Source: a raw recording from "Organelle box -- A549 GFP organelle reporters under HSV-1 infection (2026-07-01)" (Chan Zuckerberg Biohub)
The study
The archive films live A549 human lung adenocarcinoma cells, each well carrying one GFP-tagged organelle marker, uninfected or infected with mCherry-tagged herpes simplex virus 1 (HSV-1) at MOI 3, on a spinning-disk confocal.

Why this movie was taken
It is one of 9 uninfected control fields (well A5) for the G3BP1 marker; 16 infected fields (well B5) are the comparison. Nobody chose it for what it shows. Four panels show one field. Top left: GFP-tagged G3BP1, a marker for stress granules, as a maximum projection that may not span the cells' whole depth. Top right: label-free phase, one plane. Bottom left: the channel for the virus's mCherry, which fills infected cells, one plane; no virus was added to this well. Bottom right: Hoechst (DNA), one plane. There are 7 frames, at 0, 3, 6, 9, 12, 15 and 18 h after virus was added to the infected wells; 0.351 µm per pixel. Cells can move, divide or detach unseen between frames. Contrast is fixed, with gamma 0.7 for fluorescence; the brightest parts can saturate. Bleaching, drift and focus are uncorrected. Fields of one well may overlap.

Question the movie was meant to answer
Without virus, how do the G3BP1 signal, the cells and their nuclei look over 18 h, as a baseline for the infected wells?

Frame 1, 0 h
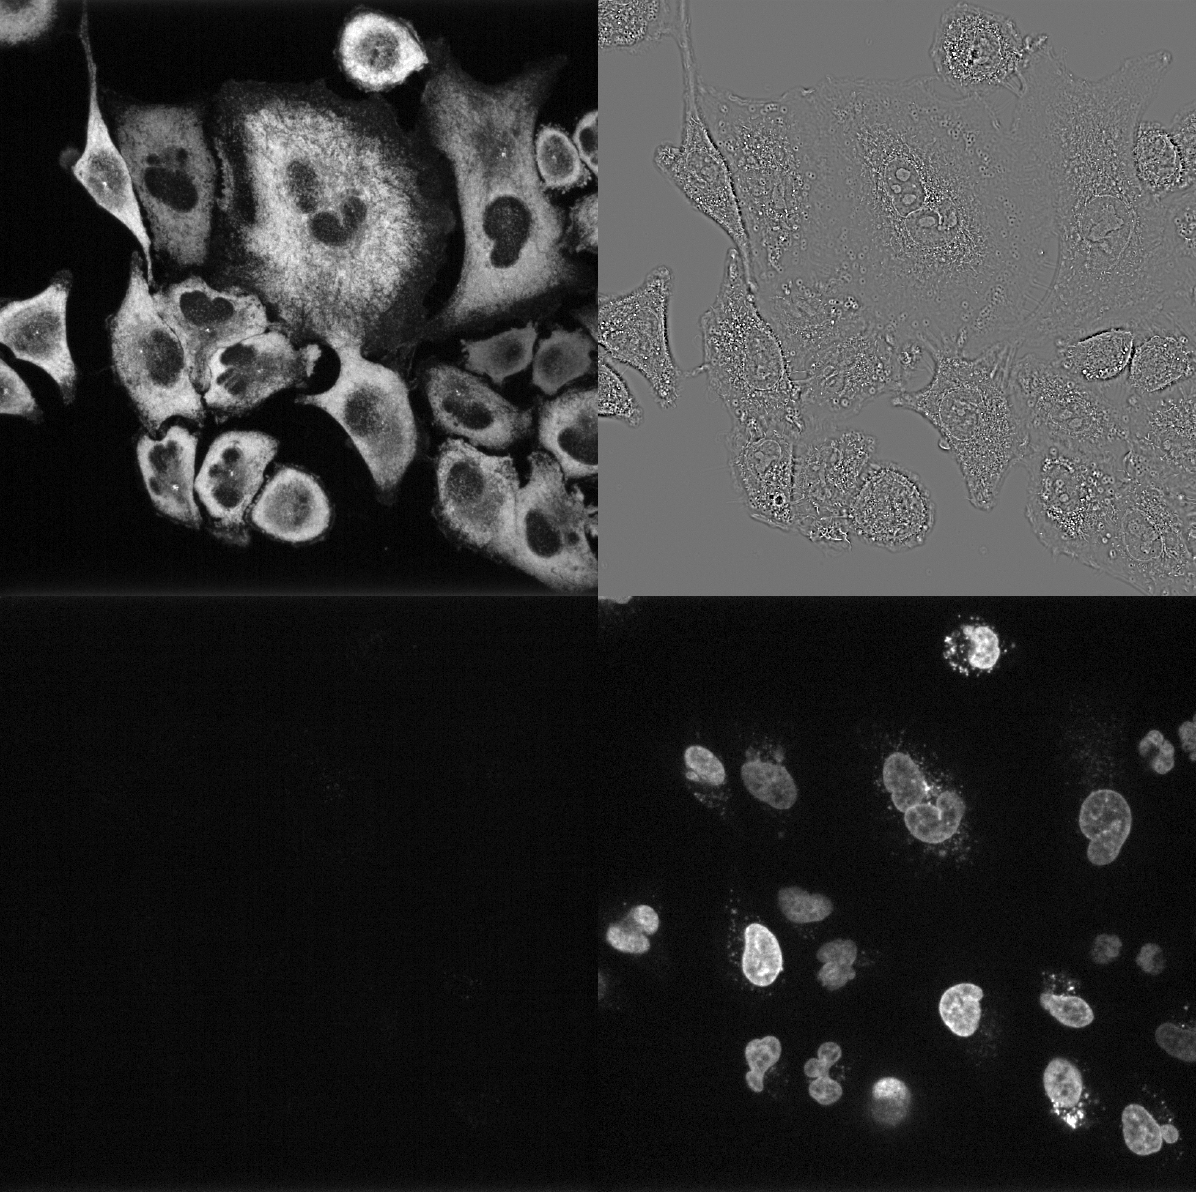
These A549 cells show no stress-granule response, which fits cells that are still translating: G3BP1 is spread through the cytoplasm and largely kept out of the nuclei, which appear as dark holes matching the Hoechst shapes. G3BP1 is an RNA-binding protein. In other work, when translation initiation stalls, for instance after eIF2α phosphorylation by PKR, the released mRNA drives G3BP1 to condense into stress granules. HSV-1 makes double-stranded RNA that can trigger PKR, but also counters that pathway; mutants lacking its vhs RNase trigger strong PKR activation and stress granules in some cell lines [PMC6821131]. The infected wells ask which side wins. This well supplies the resting baseline, and its mCherry channel is essentially dark, as expected without virus.

No cell shows the many cytoplasmic granules of a classic stress response. Several carry one or two tiny bright G3BP1 spots near the nucleus, perhaps small condensates or a centrosome-associated pool; one marker cannot tell.

The population is uneven even without virus. A giant, flat cell holds at least two nuclei and thins into a G3BP1-poor margin, and many smaller cells have lobed or fragmented-looking nuclei. These could come from recent or faulty divisions, or from a nuclear envelope still folded in cells that are not fully spread; one frame cannot tell. Hoechst specks beside some nuclei may be dye held in lysosomes. One rounded cell with a bright nucleus and many such specks could be loosely attached or unwell. Odd nuclei here therefore cannot be credited to HSV-1.

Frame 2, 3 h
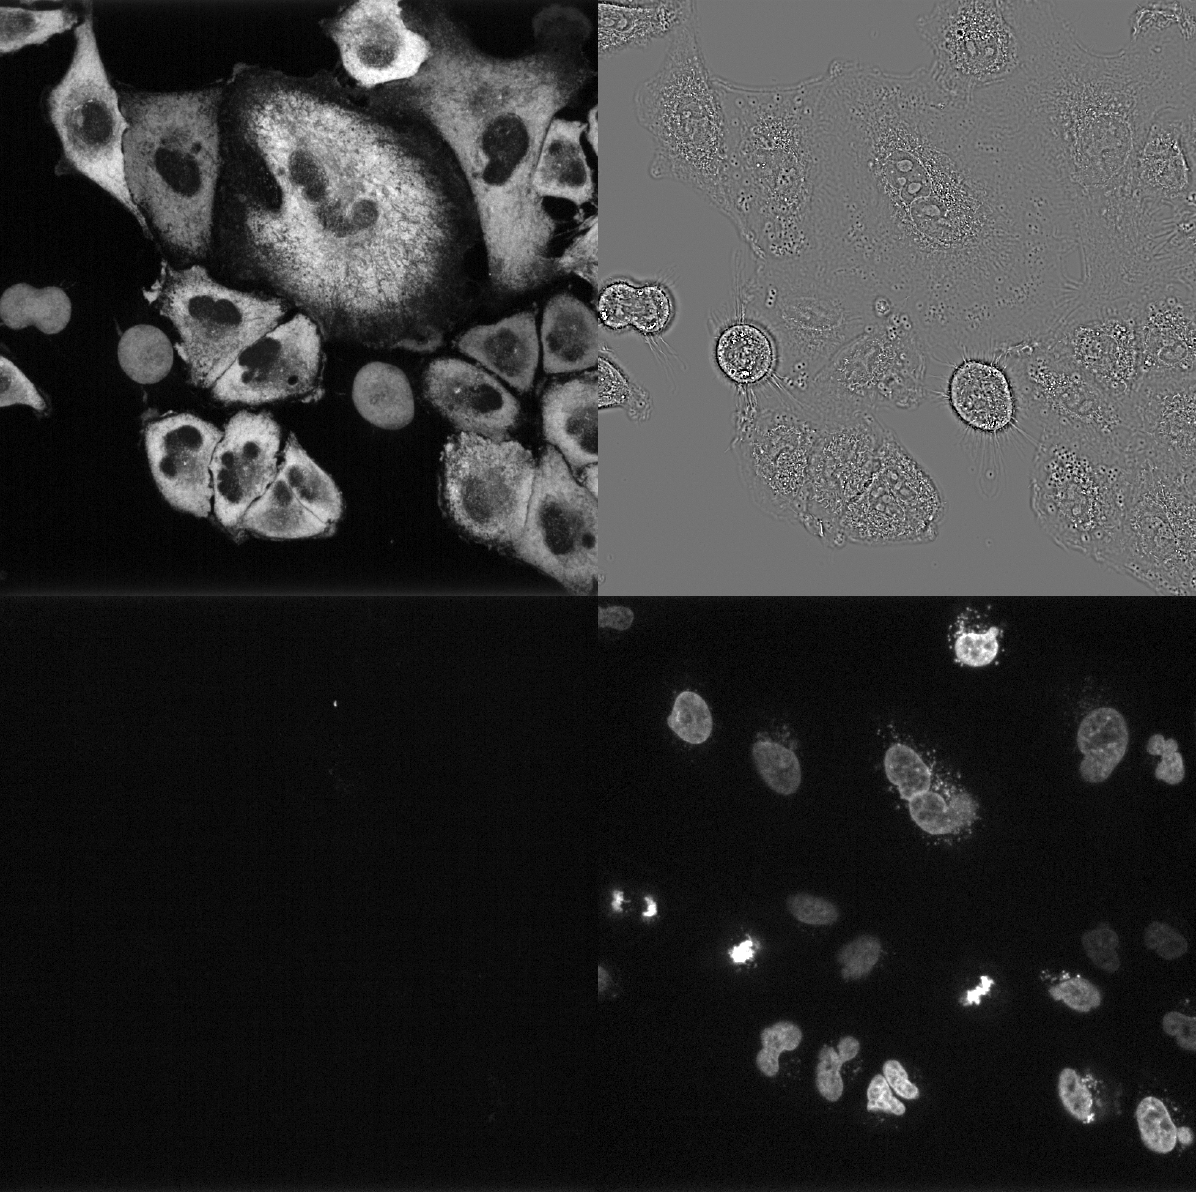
The uninfected cells are cycling. Three cells that were flat at 0 h have rounded up for mitosis: two hold condensed chromosomes in one mass, probably prometaphase or metaphase, while the third has two separated sets and a pinched waist, so it is in late anaphase or telophase. That third cell probably had the two-lobed nucleus seen in its place at 0 h, so such a nucleus does not prevent a two-way division. Retraction fibres still tie the mitotic cells to the substrate. The compact rounded cell below the cluster has been replaced by two abutting cells, each with its own nucleus, most likely daughters of an unseen division.

In the mitotic cells G3BP1 fills the whole body almost evenly and looks dimmer, in two of them at about half the cytoplasmic level at 0 h. This is expected if nuclear envelope breakdown lets it mix into the former nuclear space; limited projection depth may also contribute. They show no granules, nor do the interphase cells show a stress response.

The rounded cell that looked possibly unwell has begun to spread, so it is attached and alive. Rounding therefore need not mean HSV-1 damage, and neither does condensed DNA. The mCherry channel shows only an isolated speck, not a filled cell.

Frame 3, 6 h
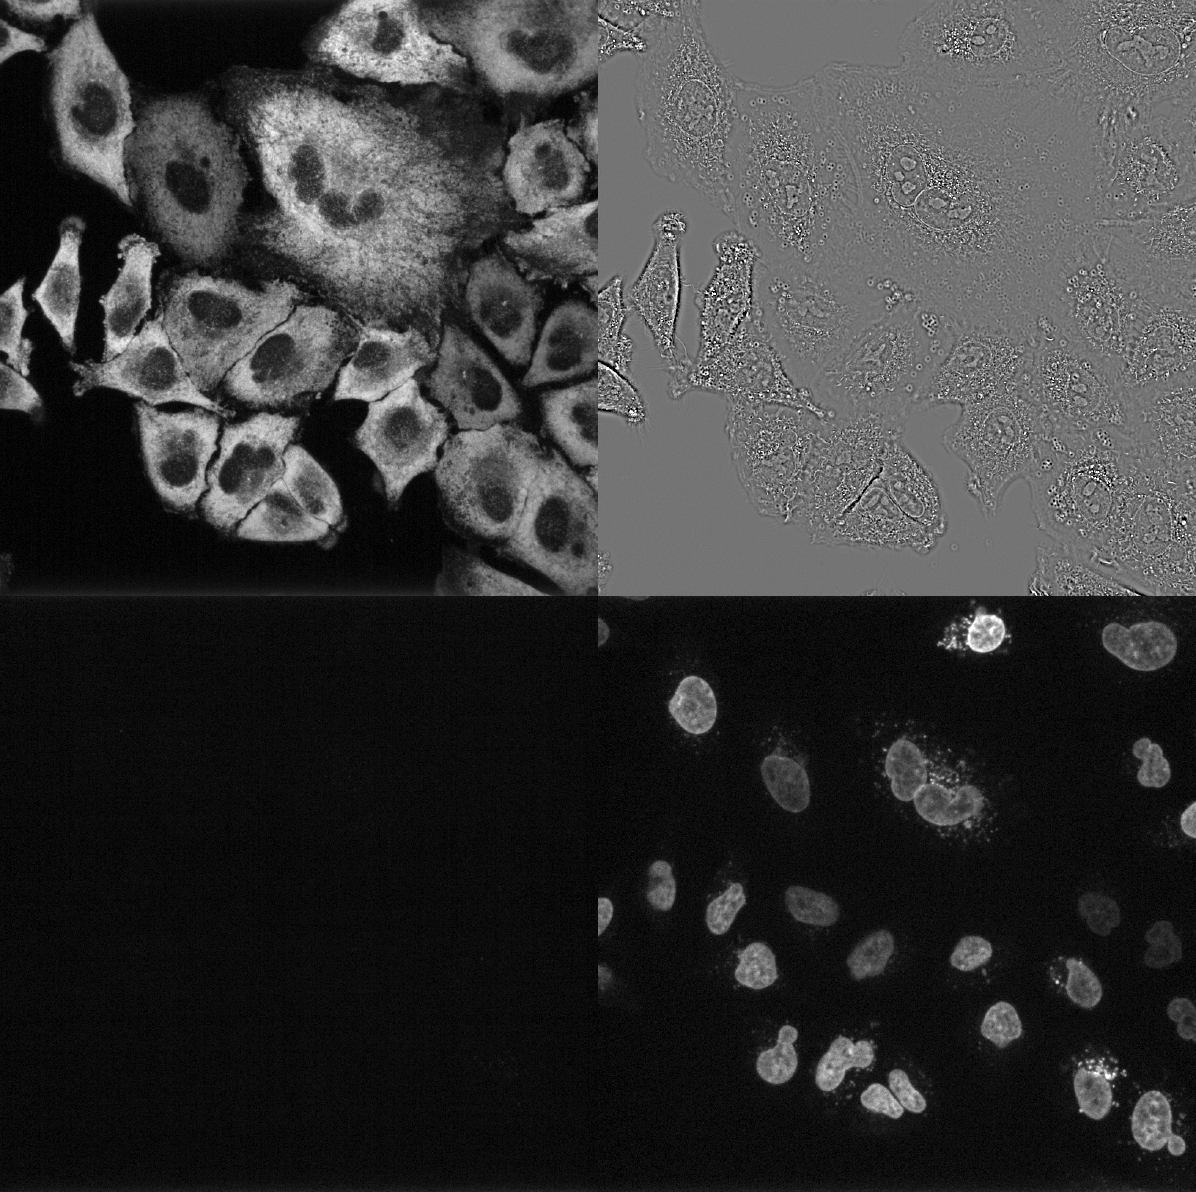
All three mitoses seen at 3 h appear to have finished. Where the rounded cells stood, there are now small, spread cells with decondensed nuclei: two abutting daughters at the site of the right-hand one, and about four more to the left, though their exact pairing is uncertain. Several daughters are elongated with ruffled, protruding tips, so they have re-adhered and are probably migrating.

G3BP1 is again kept out of their nuclei and looks brighter in the cytoplasm than in the rounded parents. This fits reassembled nuclear envelopes restoring the exclusion, and suggests the mitotic dimming was mixing or limited optical depth rather than protein loss.

The large cell with a two-lobed nucleus has apparently moved away from the giant cell, whose G3BP1-containing cytoplasm now reaches into that flank in a radiating pattern. The giant cell has not divided.

Lone juxtanuclear spots persist in some cells, but no cell forms many granules, so division itself provokes no visible stress response at this sampling. The mCherry speck has gone, consistent with debris.

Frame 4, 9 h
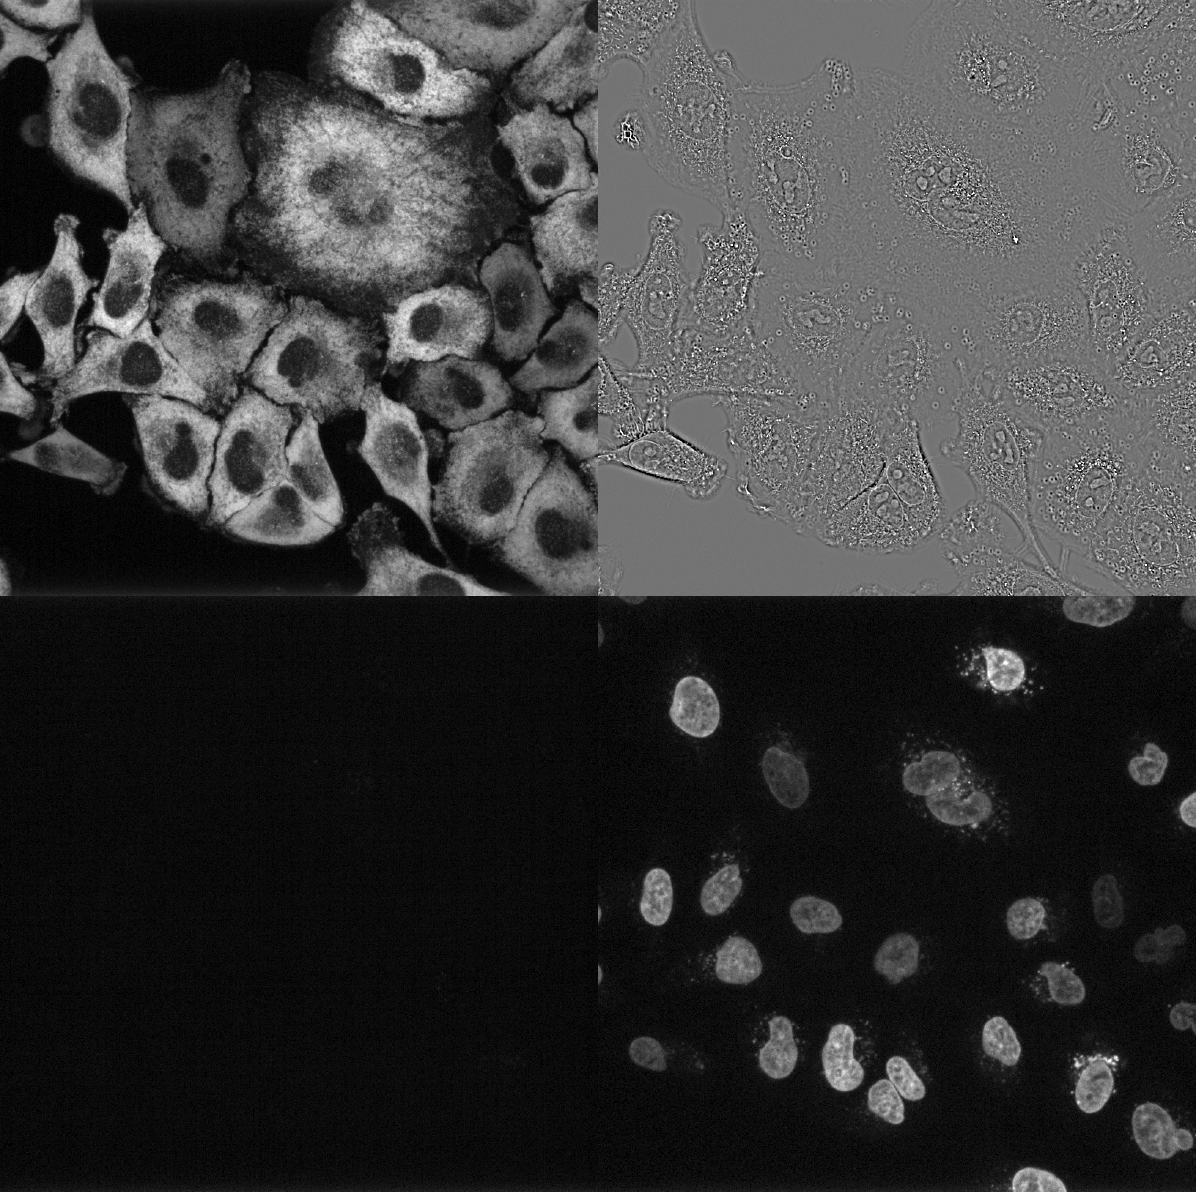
The uninfected cells are now mainly spreading and migrating: every nucleus in view is decondensed, so none is in mitosis at this time point. The daughters of the mitotic cell nearest the giant cell have separated. One has moved up beside the giant cell, while its sister has stretched out with a long tail, probably a slowly detaching rear. The small pair in the lower cluster still abut, so sisters part at different rates. Two other cells have advanced into open ground from the field's edges, one behind a broad, ruffled lamella.

The giant cell has become more evenly round, its G3BP1 radiating toward a G3BP1-poor margin on all sides. Its nuclei have shifted closer together and look less dark in G3BP1, possibly because cytoplasm lies above or below them.

Two strongly lobed nuclei in the lower cluster are now smoother and broader than at 0 h, about 145 to 180 and 165 to 205 µm² in cross-section, while their cells have stayed in interphase. In other cells, a folded nuclear envelope is smoothed as the nucleus flattens during cell spreading [PMC10308086]. That could explain this, although rotation or a change of focal plane could contribute.

G3BP1 stays diffuse, without widespread granules, so migration has not visibly triggered stress-granule assembly. mCherry remains dark.

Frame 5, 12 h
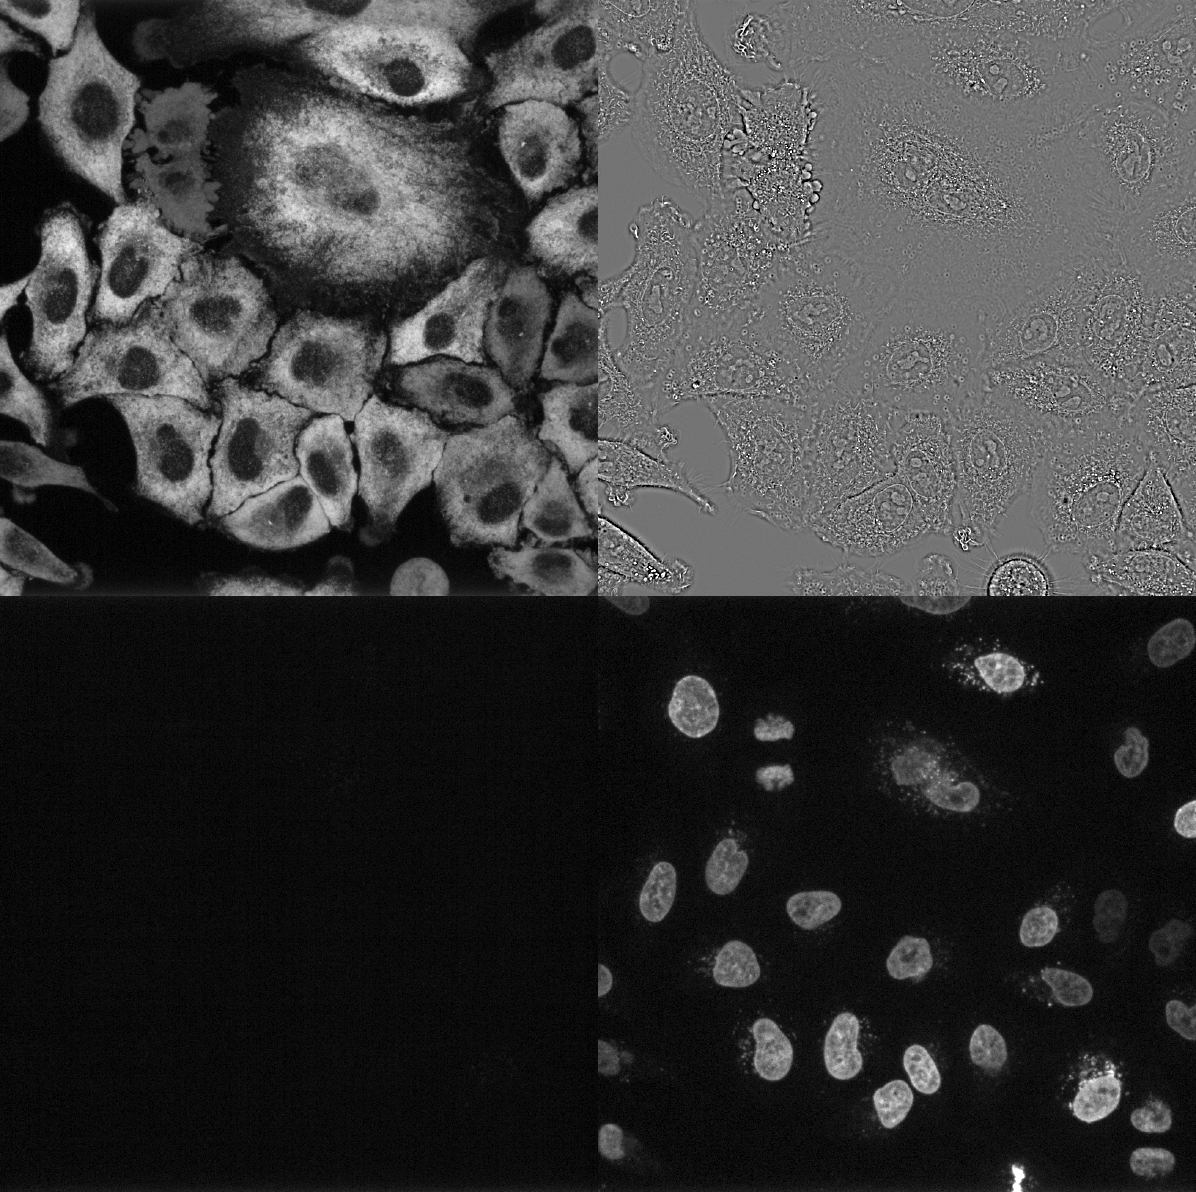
The uninfected cells are dividing again at 12 h. The dim, flat cell beside the giant cell has passed through mitosis unseen and now holds two small, compact chromatin masses, so it is probably in late telophase. Its blebbed, scalloped edges fit the cortical contractility and re-spreading of cytokinesis. G3BP1 is already reduced over both masses, either because envelopes are re-forming or because dense chromatin excludes it. This cell was dim before dividing, so expression differences also affect brightness and mitotic dimness alone is weak evidence.

A rounded cell at the lower edge, held by retraction fibres, carries a dense, narrow chromosome plate, probably metaphase. G3BP1 fills it apart from a faint dip at the chromosomes. Nearby, two nuclei of about 130 µm² each replace one budded nucleus of about 255 µm² and together hold about the same Hoechst signal, so this cell has most likely divided too, despite its bud.

The long-tailed daughter has shortened its tail, supporting rear detachment, and now abuts the lower cluster, where cells are packing together. No cell forms widespread granules, and mCherry stays dark.

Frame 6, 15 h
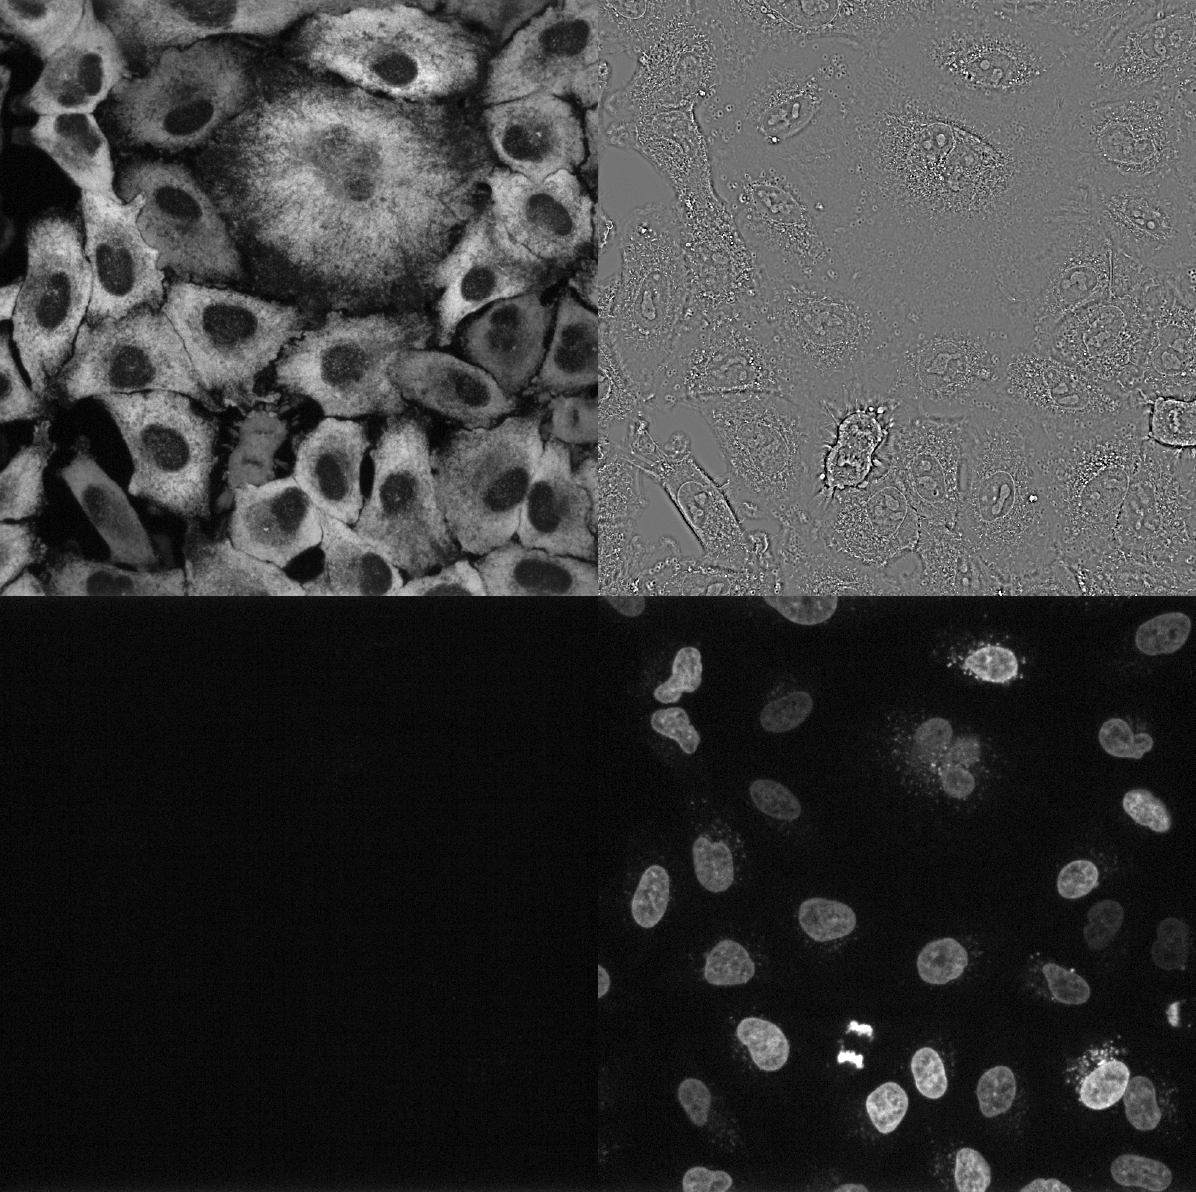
The uninfected cells keep cycling and filling open ground. The dim cell that was in telophase beside the giant cell has finished: two similarly dim, flat daughters flank it, with decondensed nuclei that again exclude G3BP1. Their inherited dimness supports a difference in expression. The rounded metaphase cell at the lower edge has also gone, and spread interphase cells occupy its place.

Another division fell wholly between frames. The bright cell on the other side of that dim pair, which had one smooth oval nucleus at 12 h, has been replaced by two abutting cells whose nuclei together hold about the same Hoechst signal. Both nuclei are lobed, so lobing can appear soon after an ordinary division without virus.

A cell of the lower cluster, flat with a bean-shaped nucleus at 12 h, is now in late anaphase or early telophase, with two separated dense chromatin plates, a blebbing edge and gaps opening to its neighbours. It was bright at 12 h, so this dimming really accompanies mitosis, though mixing, lost projection depth or both could cause it. G3BP1 dips faintly at the plates, so packed chromatin probably excludes it. A second rounded cell, cut by the field's edge, also holds condensed chromosomes.

The giant cell shows about three nuclear bodies in Hoechst but roughly two outlines in phase, so one nucleus is probably lobed. No cell forms widespread granules, and mCherry stays dark.

